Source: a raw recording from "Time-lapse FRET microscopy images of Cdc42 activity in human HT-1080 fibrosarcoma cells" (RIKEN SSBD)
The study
Human HT-1080 fibrosarcoma cells carrying one FRET sensor each, Raichu-Cdc42 (11 recordings) or Raichu-Rac1 (8), were replated on collagen-coated glass for about 1 h and filmed during spontaneous random migration, to relate local GTPase activity to edge protrusion and retraction.

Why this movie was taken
It is one Raichu-Rac1 recording of that set, not chosen for what it shows. The cell is in 10% serum, with no stimulus or drug recorded. Widefield, 60x oil; both panels show the same field (123 µm wide, 0.329 µm per pixel). Left, grey: CFP + FRET emission, the amount of membrane-targeted sensor, not activity. Right: FRET/CFP ratio, reporting Rac1 activity, blue (1.71) to red (2.31); brightness follows sensor intensity and very dim areas are black. 121 frames; the interval is uncertain (archive 10 min; about 1 min inferred more likely), so use frame numbers. Background was subtracted and channels smoothed; bleaching was not corrected, so slow whole-cell colour drift may be technical. Fine speckle is noise; ratios at dim edges or on debris are unreliable.

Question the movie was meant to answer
How, if at all, does local Rac1 activity relate to movement of the cell edge?

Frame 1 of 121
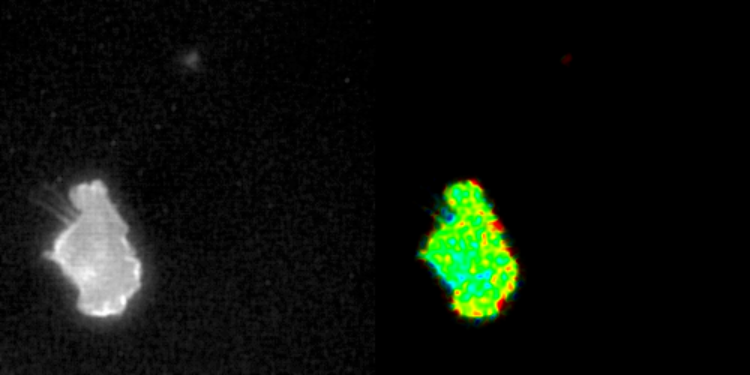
The system is a single HT-1080 fibrosarcoma cell migrating at random on collagen. In cells like this, exchange factors load Rac1 with GTP at the plasma membrane and GAPs switch it off; active Rac1 recruits the WAVE complex, and Arp2/3 then builds the branched actin that pushes out lamellipodia, while adhesions hold the new ground and myosin II pulls in the rear. Raichu-Rac1 reads the local GEF/GAP balance: on GTP loading its Rac1 binds its own PAK domain, raising FRET/CFP. The film asks whether that activity rises where and when the edge advances, or follows some other timing.

At the start the cell is compact, about 30 by 45 µm, with a narrow lobed end, a broad rounded end and no wide, thin lamellipodium, so it has probably not spread or polarised fully. Thin fibres trail from the flank beside the narrow end, most likely retraction fibres left where that edge withdrew. Sensor is concentrated along parts of the rim, suggesting folded or ruffled membrane rather than activity. Rac1 activity is intermediate, somewhat lower in the cell body and higher along the flank opposite the fibres and at the broad end. That hints at a bias away from the fibres, but the highest values lie on the dim outermost rim, where the ratio is unreliable, and one frame cannot show which edge is moving.

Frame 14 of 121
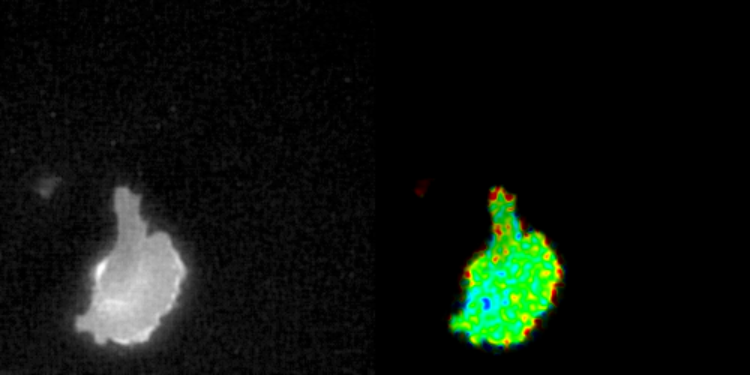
The cell has polarised and moves away from its retraction fibres. The opposite flank advances steadily, about 15 µm in 13 frames, and the broad end gains about 9 µm, probably by Arp2/3-driven actin growth. The fibre-bearing flank pulls in mostly by frame 3 and then follows slowly, supporting the retraction-fibre reading.

The cell replaces its narrow end rather than re-extending it. The old tip frays, thins to a spike at frame 4 and is nearly gone by frame 5, while the shoulder beside it bulges with a sensor-rich, probably ruffling rim. That shoulder grows into a new, thinning lobe about 5 µm long by frame 13, which is a stalk by frame 14 and may be turning into a tail. Rac1 activity is clearly raised in the new lobe at frames 5–8, while its sensor is bright enough to trust. The shoulder was mildly active beforehand, like the rest of that flank, so no separate lead can be claimed.

Rac1 activity is modestly higher along the advancing flank than in the trailing body in most frames, including frame 14. A corner of the broad end shows raised activity at frames 3–7 as it begins extending backward, and mostly lower activity at 12–14 once it stalls. Rac1 thus accompanies protrusion at several edges; ratios in the dim stalk are too noisy to add to this.

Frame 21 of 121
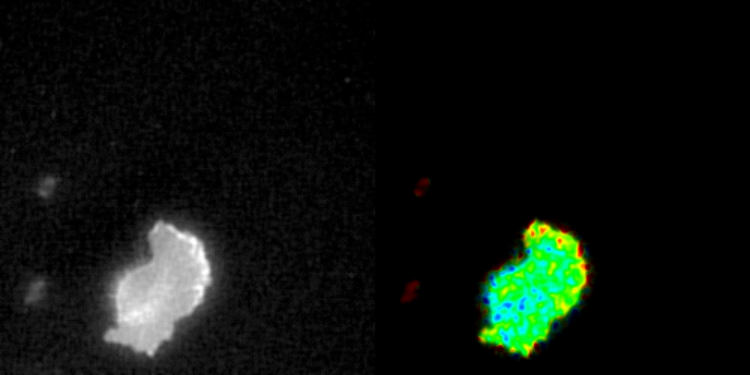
The cell lets go of its narrow end and concentrates protrusion on one front. The stalk thins to a point and shortens about 5 µm by frame 16, then is pulled in completely by frame 17, about 12 µm in one frame. Slow thinning followed by rapid recoil suggests its adhesions gave way under myosin II tension, confirming that the stalk had become a tail.

The leading flank advances about 8 µm at roughly constant speed across this release, so the tail was not obviously holding it back. After release, though, the shoulder beside the lost stalk grows into a lobe about 4 µm longer, leaving a concave flank behind it.

Rac1 activity stays higher along the leading flank than in the trailing body throughout, and rises somewhat further there at frames 19–20, in a band wider than the unreliable rim. The edge does not speed up with it, as if Rac1 marks the protruding region rather than setting its speed. The broad end's rear corner is also raised at frames 17–19, then drops at frame 20 without having extended.

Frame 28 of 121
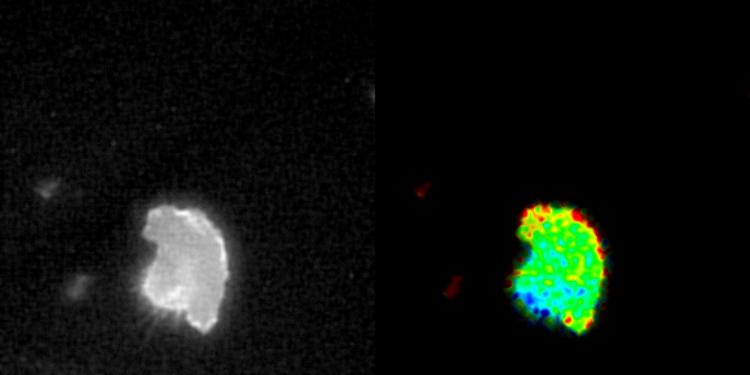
The cell withdraws its broad end and becomes a crescent, with protrusion along the convex front and contraction behind it. The front flank advances about 6 µm and the lobe beside the lost stalk about 5 µm. The broad end's rear corner shrinks to spikes by frame 25, then the whole rear margin pulls in roughly 10 µm by frame 28, leaving fine retraction fibres. Myosin II contraction with staged adhesion release probably drives this. The front corner of the broad end keeps extending and becomes the crescent's second tip.

Rac1 activity now separates clearly: high in the lobe from frame 25 and in the new tip, lowest in the retracting rear, where bright sensor makes the ratio more trustworthy. The rear corner's activity rises again at frame 22, then falls by frame 23, before most of its withdrawal. Loss of Rac1 may thus permit retraction, though one event cannot show cause. The lobe stays active even as its advance slows, again arguing that Rac1 marks the protruding region rather than its speed.

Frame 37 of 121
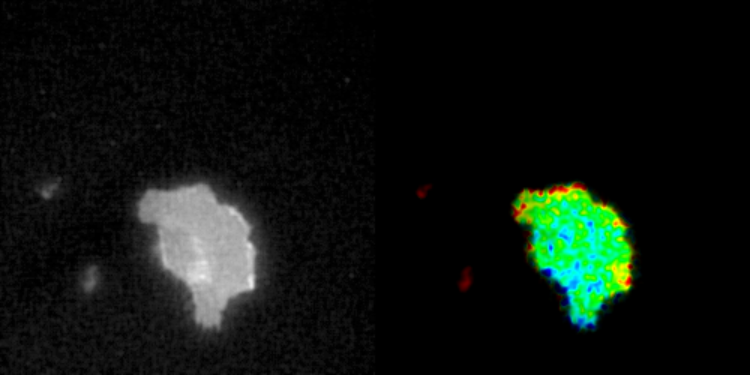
The cell rotates its front and turns its former second tip into a tail. The convex flank advances about 9 µm and the edge by the persistent lobe about 7 µm, while the old rear keeps pulling in. By frame 33 the flank builds a new corner beside the tip, leaving the tip as a separate process. That process extends only about 3 µm, stalls, narrows, and withdraws about 5 µm between frames 35 and 37, probably through actomyosin contraction and weakening adhesion.

Rac1 activity is high in the tip at frames 29–30 and drops toward the cell average at frames 31–32, yet the tip still extends about 2 µm more by frame 33, so the first loss does not stop growth at once. After a brief partial rise at frame 34, activity is back near the average at frame 35 and falls well below it at frames 36–37, as the tip withdraws. Loss of Rac1 thus begins before retraction and deepens with it, which fits a permissive step but does not show one. In the new corner, activity broadens most clearly by frame 37, after outgrowth began. Rac1 may therefore reinforce or sustain this protrusion rather than start it. The general ratio decline could be bleaching, but these opposite local changes could not.

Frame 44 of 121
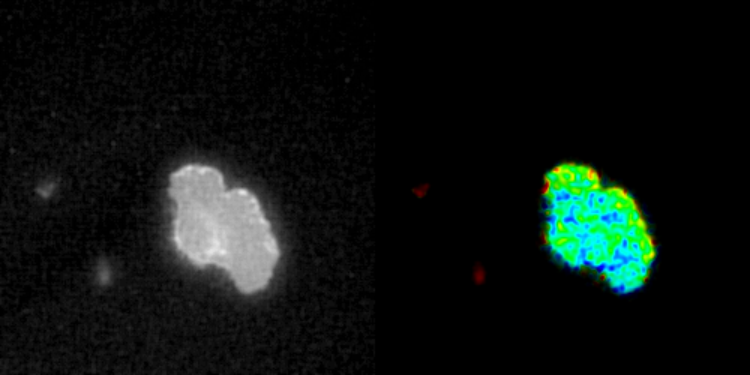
The cell discards two processes and moves its protrusion onto the flank and a new lobe. The old tail holds through frame 38, recoils about 6 µm by frame 39 and is absorbed by frame 41, with Rac1 activity low at its base. Adhesion release under myosin II tension probably explains this jump.

The convex flank advances about 8 µm, and beside it a blunt lobe pushes out about 6 µm from the formerly persistent one, keeping raised activity as it grows. The persistent lobe's outer end narrows by frame 41 and disappears by frame 44, mostly in the last frame. Its activity stays above the body's through frame 43, although the process is dim. If real, this weakens the idea that Rac1 must fall before retraction.

The new corner lengthens about 3 µm by frame 41, then slips back. Its activity falls clearly only at frames 43–44, after growth stops, so here Rac1 loss follows the stall rather than predicting it.

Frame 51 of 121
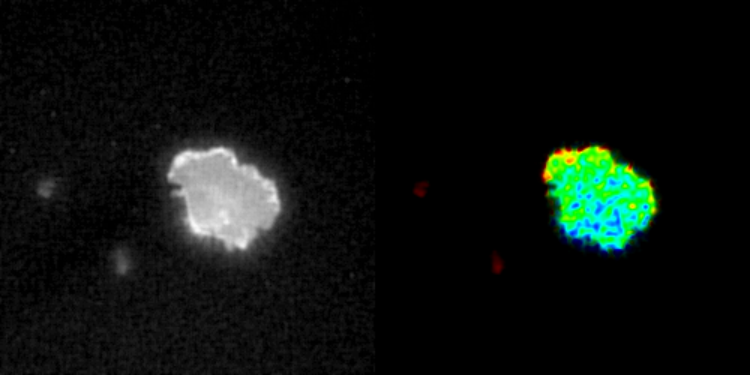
The cell discards the corner it had stalled and withdraws its rear, becoming compact behind a front made of the blunt lobe and the adjoining convex flank. The corner frays and shortens about 5 µm by frame 47, then loses roughly 8 µm more by frame 49 and is absorbed. This again fits myosin II tension pulling until adhesions release. The opposite rear margin pulls in about 8 µm, leaving short spikes, while the lobe advances about 6 µm and the flank about 8 µm without a jump when the corner goes. Sensor brightens around much of the rim, probably because shrinkage and ruffling fold membrane there.

Rac1 activity stays slightly below the cell average in the corner while it shortens slowly, and is lowest at frame 48, during the fast withdrawal rather than before it. With the earlier fall, the order here is stall, partial Rac1 loss, slow withdrawal, then deeper loss with recoil, so loss may permit retraction without causing the stall. The lobe keeps the highest activity, dipping at frames 47–49 and recovering by 50–51 with no matching change in its advance. Rac1 thus still marks where the cell protrudes better than how fast.

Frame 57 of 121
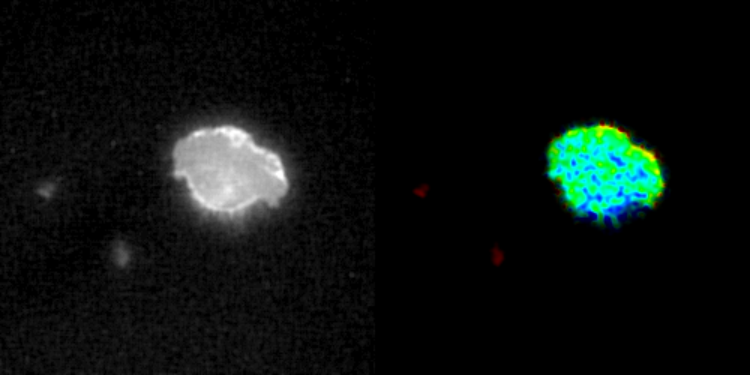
The cell sheds its last tail and moves protrusion off the blunt lobe's outer tip, keeping one convex front. The front advances about 8 µm at a near-steady pace. The rear corner holds nearly still through frame 53 while the margins beside it pull in. It then narrows to a spike and slips back about 4 µm by frame 56, and recoils about 5 µm more at frame 57, leaving fine retraction fibres, again as expected if myosin II tension breaks the last adhesions.

Rac1 activity in that corner is near or slightly above the cell average at frames 52–53 and falls below it at frames 54–55, as the corner narrows and begins to slip. The fall therefore leads the fast recoil but not the start of withdrawal.

The lobe's outer tip extends about 3 µm by frame 55 with high activity, then pulls back about 4 µm by frame 57 as activity falls, with no visible lead. Ratios drop across the cell too, but the flank stays raised, so the lobe's loss is probably real. Rac1 loss may therefore accompany retraction as well as precede recoil, and no fixed order holds.

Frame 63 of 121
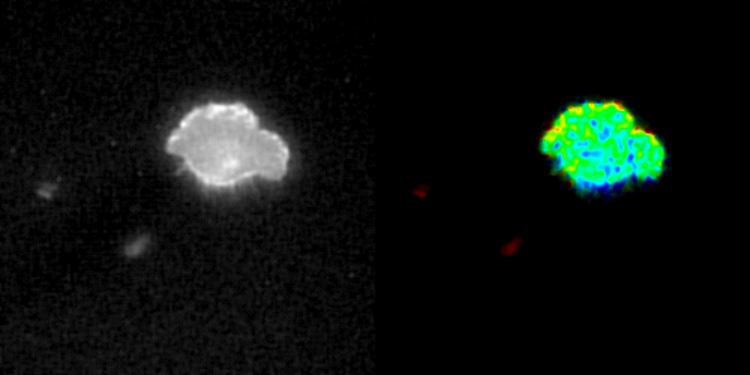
The cell keeps its front–rear polarity and translocates, its front dividing into two lobes that share the advance. The main convex front gains about 8 µm at a near-steady pace, and the side lobe about 6 µm along the same direction, so the cleft between them deepens. The rear follows by about 9–10 µm, trailing short retraction fibres, as expected when myosin II contraction and adhesion turnover keep pace with actin growth in front.

Rac1 activity remains raised along both lobes and lowest at the rear margin, again marking direction better than speed. At the end opposite the cleft, activity rises by frame 58 and stays high through frame 61, though that edge gains only about 2 µm outward. Its rear corner still reads high at frames 61–62 while slipping back between 1 and 2 µm per frame, and drops at frame 63. Prior Rac1 loss may not be obligatory, but this corner is small and dim, so the exception is weak.

Ratios recover across the cell at frame 58, and the lobe tip recovers with them, so the loss there at frame 57 was brief.

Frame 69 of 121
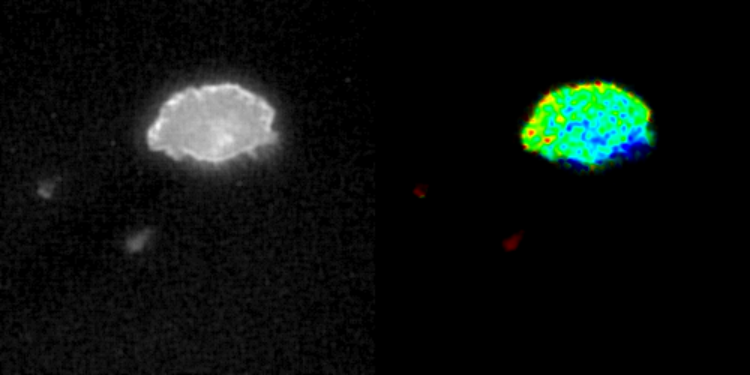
The cell gives up its side lobe and turns its advance toward the opposite end, again becoming a single convex front. The main front gains about 6 µm. The lobe loses its sensor-rich rim by frame 66, probably as ruffling stops, then narrows; its rear corner holds through frame 66 and pulls in about 8 µm by frame 69, leaving short fibres, as expected from myosin II contraction with staged adhesion release.

Rac1 activity in the lobe declines over frames 65–66, as ruffling stops and before most of the withdrawal, and is lowest at frames 68–69. Rac1 loss thus again precedes most of the retraction, though the order is not fixed.

The opposite end does the reverse. Its activity, already raised, peaks at the tip in frame 65; the tip then advances about 5 µm by frame 69, against 1–2 µm over frames 63–65. Rac1 may therefore prime this edge before it moves, unlike the earlier new corner, but the lead is short and rests on one event.

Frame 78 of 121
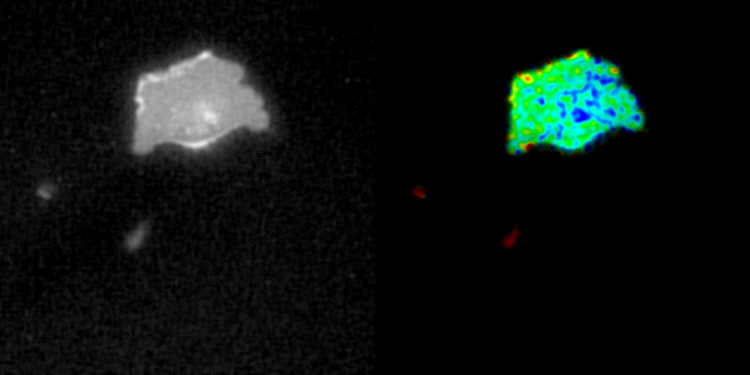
The cell splits its leading end, moving protrusion from the old tip to a new corner beside it. The tip advances about 5 µm by frame 73, then stalls and narrows by frame 77. The neighbouring flank grows into a corner that extends about 10 µm, mostly after frame 73, while the main front gains a near-steady 10 µm. The rear follows by about 4 µm and turns concave between the cell's two ends, probably because myosin II pulls its margin in while adhesions hold the ends. The shoulder at the other end also draws in.

Rac1 activity is raised along the flank by frames 69–73, before the corner stands out, and persists there through frame 78. This fits priming, but the whole end was active, so Rac1 did not single out the corner. Tip activity, high at frame 73, weakens by frames 77–78 after the stall, again suggesting Rac1 loss follows stopping. The low-activity rear zone shrinks as that margin withdraws, weakening the front–rear contrast.

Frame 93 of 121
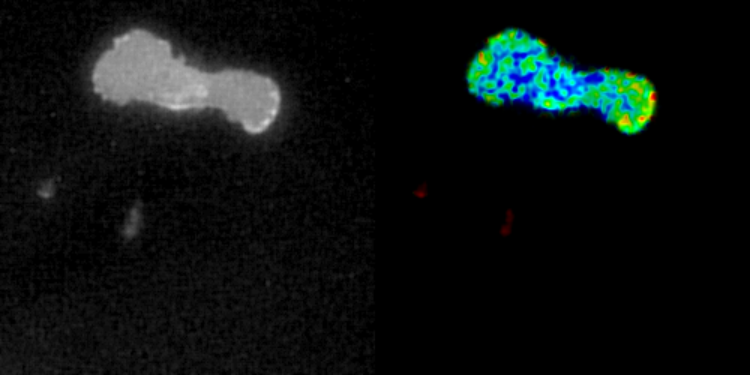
The cell abandons its single convex front and becomes bipolar, with two opposed lobes pulling out a narrow waist. The old tip is absorbed by frame 81, and the new corner rounds into a lobe that advances about 13 µm at a near-steady pace. The main front narrows to a finger that gains about 9 µm by frame 85, slips back, and is gone by frame 91. Actin growth at both ends and myosin II contraction between them probably make this shape.

The end with the retracting shoulder gives a clear test. It withdraws about 8 µm by frame 82 with Rac1 activity at or below the cell average, even as a sensor-rich patch, probably folded or ruffling membrane, appears on its rim. Activity is raised only at frame 83, the frame in which the edge starts moving out again, and strengthens from frame 86 through most of the 11 µm outgrowth. Rac1 activation thus coincides with the reversal and grows with the protrusion, and no lead is resolved.

In the finger, activity is slightly raised through frame 84, near the cell average by frames 85–86 as it narrows and stops, and low by frame 88, before final withdrawal. The other lobe's activity weakens at frame 93 while it still creeps forward.

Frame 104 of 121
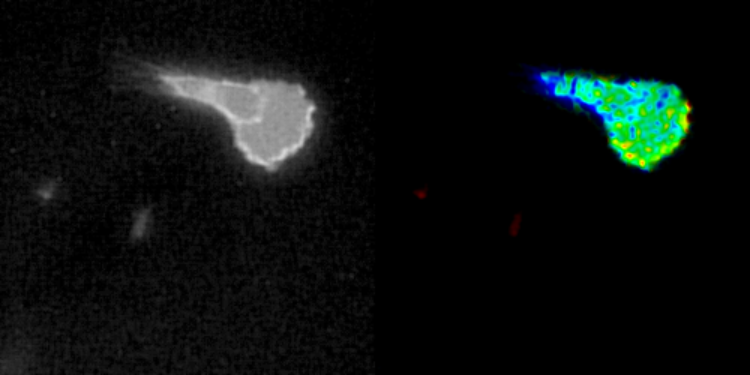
The cell resolves its bipolar state: one lobe wins as the front, and the other becomes a tail. The losing lobe stops advancing after frame 93 and narrows from its outer flank, its far end slipping only a few µm through frame 100. It then recoils about 15 µm between frames 102 and 104, leaving fine retraction fibres, as expected if myosin II tension breaks the last adhesions. The winning lobe advances about 11 µm forward and sideways at a near-steady pace. It does not surge as a whole at release, but its sideways tip jumps about 3 µm at frame 104, against about 1 µm per frame before. The sensor-rich rim and the curved line inside the cell at frame 104 are probably folded membrane and the body sliding into the front.

Rac1 activity in the losing lobe, already weakening at frame 93, lingers at its outer corner through frame 97 and is low by frames 99–100. The fall thus accompanies narrowing but precedes recoil, consistent with Rac1 loss permitting retraction. The winning lobe keeps raised activity while its rim fluctuates without matching changes in speed, so Rac1 predicts which end persists better than how fast it moves.

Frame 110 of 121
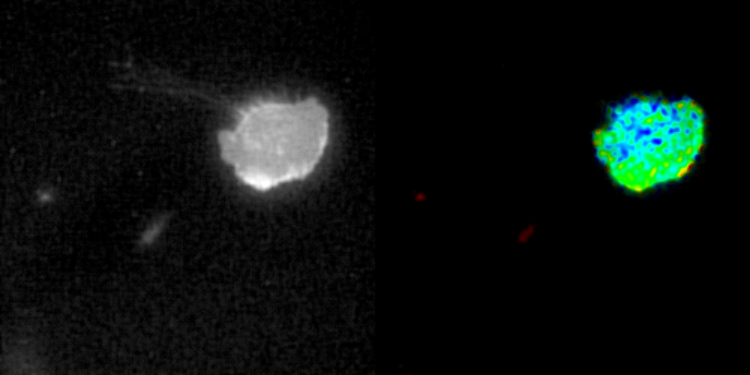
The cell finishes absorbing its tail, rounds into one compact body and turns its advance sideways. The tail pulls in about 19 µm by frame 107, fastest at frames 105–106, leaving long retraction fibres, as expected if myosin II retracts it once adhesions fail. The internal line fades as the tail enters, supporting transiently folded or overlapping membrane. The margin opposite the tail gains about 3 µm by frame 107, then only 1 µm, while the adjoining front goes from about 2 to 5 µm over the same spans. The flank opposite that front holds through frame 107, then withdraws onto short fibres.

Rac1 activity along that flank falls by frame 107, before most of this withdrawal, though absorbed low-activity tail membrane may contribute. The faster front has a broad raised band by frames 107–109, but was already active at frame 104. Rac1 thus marks this margin before its faster advance without clearly timing it; the front's bright sensor at frame 110 is probably a ruffle.

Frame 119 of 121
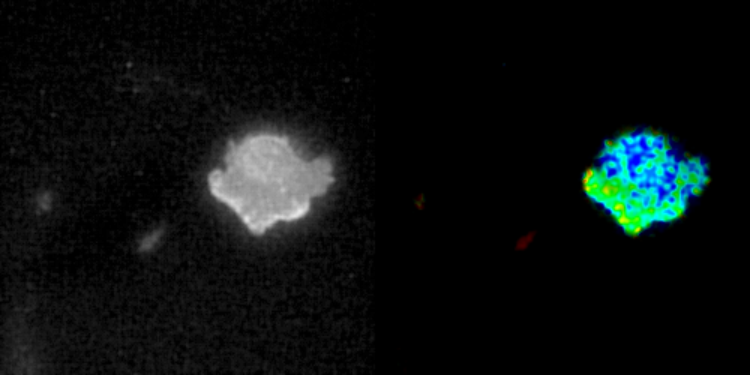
The cell restores a clear front–rear axis along its new course. The front advances about 14 µm, near-steadily at 1.5 µm per frame, while the opposite margin follows by about 11 µm, leaving short spikes, as expected if actin growth and myosin II contraction keep pace. The old tail's retraction fibres fade behind it.

Rac1 activity stays raised along the front and is lowest at the rear, and by frame 114 it is strongest toward one side. A corner then grows there, about 3 µm sideways from frame 116, leaving a straight, sensor-rich edge between it and the foremost tip. Activity thus preceded this turn, but since the front was broadly active, it fits priming without proving it.

The side process opposite that corner is most active at frames 113–114, as it starts to extend. It gains about 2 µm by frame 116 with activity already weaker, then stalls and slips back as the flank behind it withdraws, its activity at or below the cell average by frames 117–119. Here Rac1 activity is highest early in the outgrowth and fades before it stops. Activity still marks direction better than speed.

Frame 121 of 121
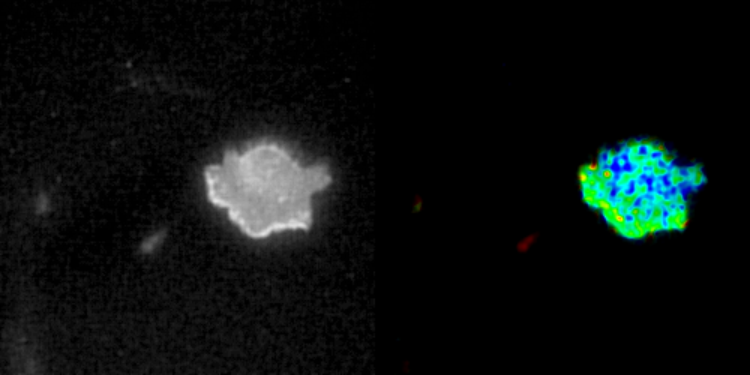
The cell ends the recording still polarised, but spreads protrusion across several front corners. The foremost tip slows to about 1 µm over two frames and rounds off, while the straight edge beside it becomes notched. The active corner gains about 1 µm sideways despite the strongest Rac1 signal. At the front's other end, a corner advances about 4 µm in two similar steps. Its activity is at the cell average at frame 119, slightly raised at 120 and plainly raised only at 121, so it rises with the outgrowth and no priming lead is resolved. The rear follows by about 3 µm, and the stalled process narrows with low activity at its base, probably under myosin II tension.

Across the movie, Rac1 activity best marks which edges protrude and persist: local activity correlates with edge movement at about 0.7, but only about 0.2 with speed among advancing edges. The match is best within about one frame of the movement, so a general lead is not resolved. Its loss typically follows stalling and deepens as an edge withdraws, compatible with a permissive role. One unperturbed cell cannot establish causation.

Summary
This HT-1080 cell migrates by building protrusions at some edges and withdrawing others. In such cells Rac1 is known to drive branched actin through WAVE and Arp2/3, while myosin II pulls in the rear; this movie shows only Rac1 activity and shape. The compact cell polarised by frame 14, with Rac1 activity modestly higher along the advancing flank, and replaced its narrow end with a new lobe from the shoulder beside it. It repeatedly chose new fronts and discarded old processes, which often narrowed and recoiled (frames 17, 39, 47–49, 57), probably as adhesions failed under tension. By frame 63 it had moved roughly 55 µm and its front had split into two lobes. It dropped the side lobe by frame 69, then became bipolar by frame 93, with two lobes pulling out a waist. One lobe won, the other recoiled at frames 102–107, and the cell reversed its earlier course, so its distance from the start fell from about 70 to 60 µm. It re-formed a clear front–rear axis by frame 119 and ended with several front corners.

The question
Partly answered. Rac1 activity is higher where the edge protrudes and lower where it withdraws: near-edge activity correlates with edge movement at about 0.7, and two other Rac1 cells give 0.63–0.65. It tracks speed poorly, about 0.2 among advancing edges here (0.25–0.34 in those cells). The match is best within about one frame of the movement. Activity slightly preceded outgrowth at frames 65–69, but rose with it at 83 and 121 and strengthened after its start by 37; few edges here switch on, so a consistent lead is not shown. Other biosensor studies also often find edge velocity peaking before Rac1 activity [PMC10297213]. Loss of activity typically follows stopping, and deepens as the edge withdraws; in several processes it began before the fast recoil (31–37, 43–49, 54–57, 99–104). Noisy dim edges, an uncertain interval and the lack of any perturbation leave cause unresolved.

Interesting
1. The bipolar cell resolved a contest between lobes (frames 93–104). The loser's Rac1 activity faded before recoil while the winner's stayed raised. The lobes may compete for tension or for Rac1 activators. Sequence fairly sure, mechanism speculative. Test: photoactivate Rac1 in the weakening lobe and see whether it wins.

2. The front kept a near-steady pace through abrupt tail releases (frames 17 and 102–104), apart from one local 3 µm jump at frame 104. Rear drag may therefore not limit advance much; actin assembly or new adhesion might. Moderately sure for frame 17, less for the later release. Test: cut the tail by laser while imaging actin flow and adhesions.

3. A withdrawing shoulder reversed at frames 82–83. A sensor-rich patch appeared on its rim at frame 82 while Rac1 activity was still average; activity rose at 83 as outgrowth began, and about 11 µm of growth followed. Folding or ruffling of membrane may come before Rac1 activation at such a switch. Low confidence, from one event with a one-frame difference. Test: image an inert membrane marker and actin with Rac1 at shorter intervals, then inhibit Rac1 at reversal.

